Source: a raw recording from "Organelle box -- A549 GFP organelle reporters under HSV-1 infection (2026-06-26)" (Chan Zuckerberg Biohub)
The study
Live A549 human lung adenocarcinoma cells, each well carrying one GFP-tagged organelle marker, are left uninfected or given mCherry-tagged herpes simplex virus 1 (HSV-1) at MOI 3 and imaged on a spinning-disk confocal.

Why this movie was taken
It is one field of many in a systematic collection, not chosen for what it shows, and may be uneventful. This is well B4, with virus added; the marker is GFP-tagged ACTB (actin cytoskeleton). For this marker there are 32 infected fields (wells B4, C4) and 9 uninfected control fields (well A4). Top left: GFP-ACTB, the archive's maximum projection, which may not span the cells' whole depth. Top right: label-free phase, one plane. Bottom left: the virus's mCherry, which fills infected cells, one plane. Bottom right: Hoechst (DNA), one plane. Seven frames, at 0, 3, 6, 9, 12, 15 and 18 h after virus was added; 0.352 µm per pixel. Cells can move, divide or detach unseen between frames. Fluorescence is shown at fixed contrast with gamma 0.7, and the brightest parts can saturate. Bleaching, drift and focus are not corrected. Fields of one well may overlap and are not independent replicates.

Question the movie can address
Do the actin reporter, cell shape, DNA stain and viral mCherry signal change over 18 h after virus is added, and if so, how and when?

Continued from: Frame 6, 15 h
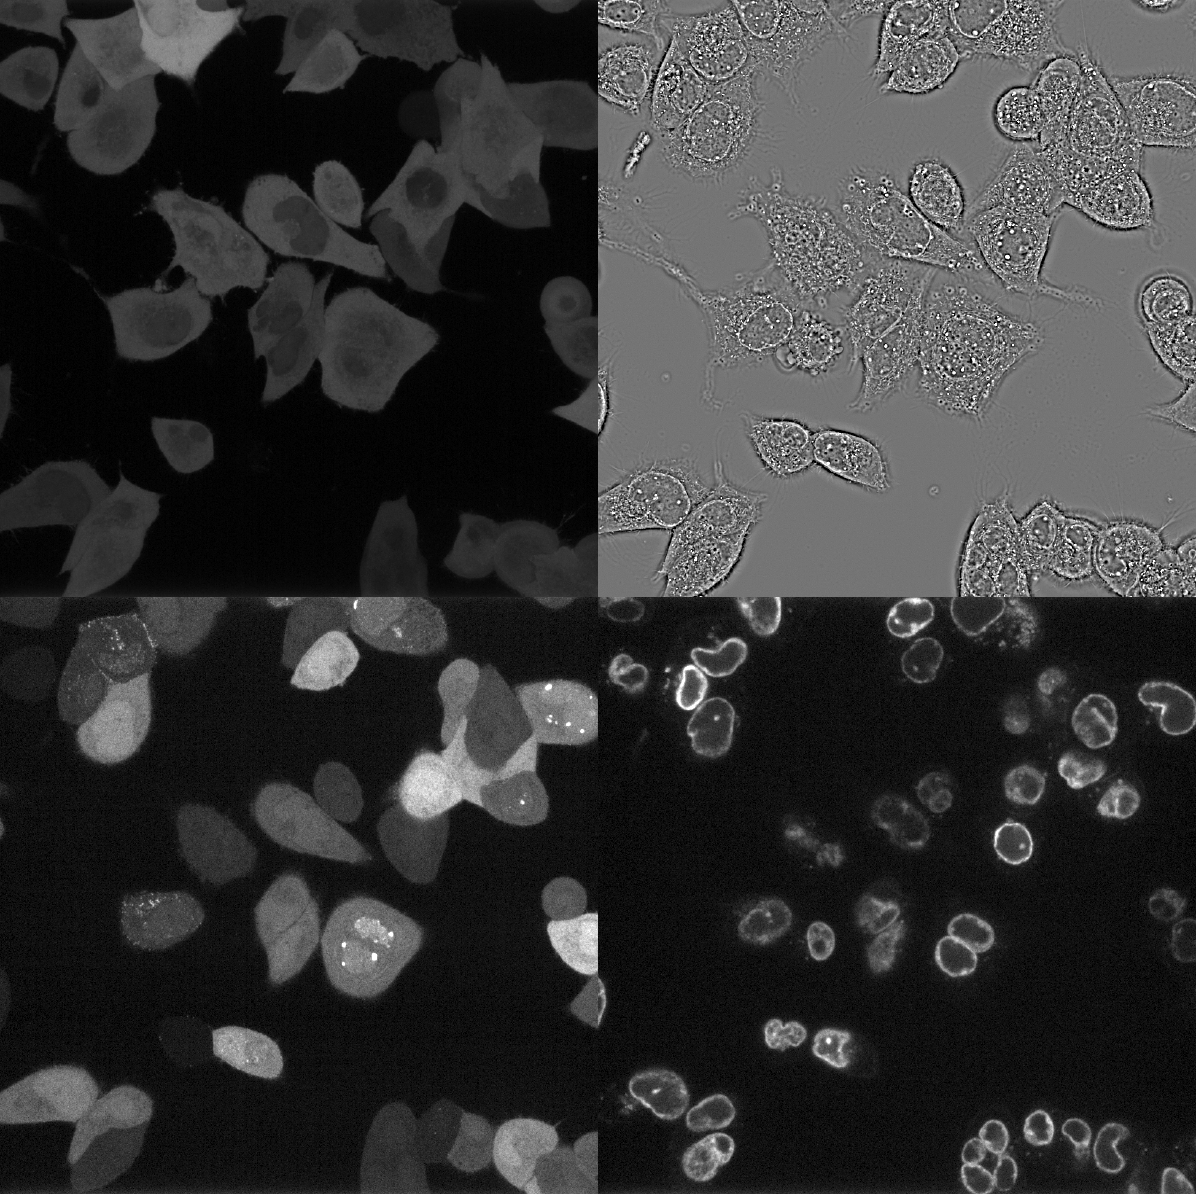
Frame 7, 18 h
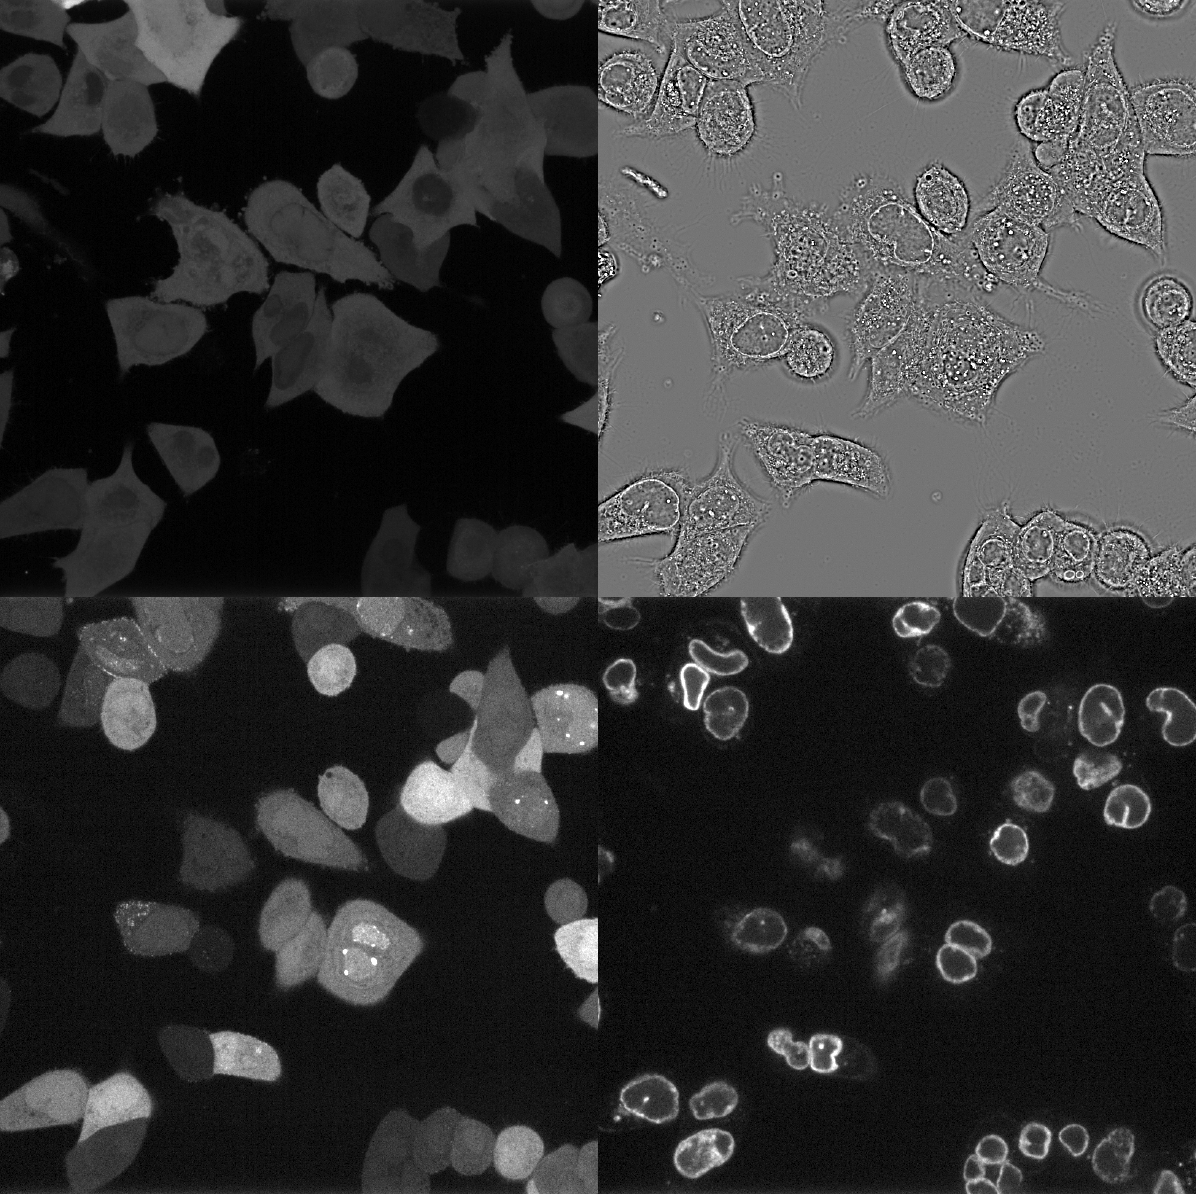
Viral gene expression and chromatin displacement are still advancing at 18 h without widespread cell loss. Two bright mCherry cells round up, while a bright cell and its dim, sharply bordered neighbour lie flatter together, so adhesion still varies from cell to cell. One textured, clumped nucleus has become a hollow Hoechst ring with a central bar, and its cell now shows two mCherry foci near the nuclear margin instead of one, as expected if viral protein gathers as replication compartments expand. The binucleate cell keeps its large foci and granular mass, suggesting stable assemblies.

The blebbing cell from 15 h is now smooth, round and faintly mCherry-positive with clumped chromatin, so its blebbing preceded detectable expression and was not immediately terminal.

The presumed daughters still share one outline around two faint chromatin masses, with no seam, while the neighbouring pair shows two mCherry lobes and a clear seam.

GFP-ACTB remains mostly diffuse: cell shape changed repeatedly without obvious stress-fibre assembly. The reporter has dimmed by about a third since 0 h, against 5–15% in uninfected fields on the same schedule, so bleaching alone does not explain it; reduced host expression is a likely contributor. Uninfected cells spread to fill the field and keep filled, textured nuclei, which ties the retraction and hollowing to virus addition.

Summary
A549 cells use actin to hold their shape and grip the substrate, while HSV-1 takes over the nucleus to express and copy its genome. At 0 h the cells are spread, with mostly diffuse GFP-ACTB, textured nuclei and no detectable mCherry. By 3 h many are rounding before viral expression is visible. At 6 h faint mCherry marks perhaps a dozen cells, and several nuclei have become thin Hoechst rims around dark interiors. By 9 h most cells express mCherry; from 9 to 15 h it brightens and gathers into foci in some, while some rounded cells partly respread. By 18 h hollow nuclei are common, as expected if unlabelled replication compartments push chromatin outward [PMC6832731], yet most cells remain attached. Uninfected fields do the opposite: cells spread, some divide, and nuclei stay filled.

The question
Largely answered. mCherry is absent at 0 and 3 h, faint at 6 h, widespread by 9 h and brighter through 18 h, at very different levels between cells. Hoechst changes from textured nuclei at 0 h to unmistakable hollow rims at 6 h, increasingly common through 18 h; a milder shift toward the rim at 3 h is absent from controls. Retraction also appears at 3 h: reporter-covered area falls from about 61% to 35% at 9 h and recovers only to 41%, while three control fields rise from about 39–46% to 87–91%. GFP-ACTB stays diffuse without clear stress-fibre gain and dims by about a third, against 5–15% in controls. Two other infected fields, one from another well, follow the same course. Retraction, hollowing and extra dimming therefore go with virus addition, not imaging alone. The movie cannot separate viral gene expression from effects of the inoculum, and all controls come from one well whose mock treatment is not described.

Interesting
1. Chromatin displacement follows mCherry only loosely. Brighter nuclei tend to be hollower at 6 and 9 h, but a dim cell has a sharply hollow nucleus from 9 to 18 h. Its much brighter neighbour was hollow at 6 h and looks more textured at 18 h, which a shift of the single plane could explain. Reporter level may therefore be a weak guide to replication progress; test with z-stacks and ICP8 staining.

2. Two nuclei share one seamless GFP outline at 0 and 3 h, lie in a flat and a round cell with a visible boundary at 6 h, and share one outline again from 9 h, with large mCherry assemblies over both hollow nuclei by 15 h. A binucleate cell that pulled apart and rejoined, or two joined sisters, fits as well as virus-driven fusion. The presumed daughters that merge by 15 h are equally open to failed cytokinesis, fusion or a misread division. Test with membrane dye, minute-scale imaging and glycoprotein B mutants; capsid and ICP8 staining could identify the assemblies.

3. Some cells regain adhesion while viral expression rises. Rounding is therefore reversible in individual cells and not simply the start of death, although the field as a whole stays retracted. In fibroblasts HSV-1 lowers integrin-adhesion proteins by 8 h [PMC7925104], so how these cells reattach is unclear. Test with mock and UV-inactivated virus, tracking paxillin and a filament-specific actin probe.

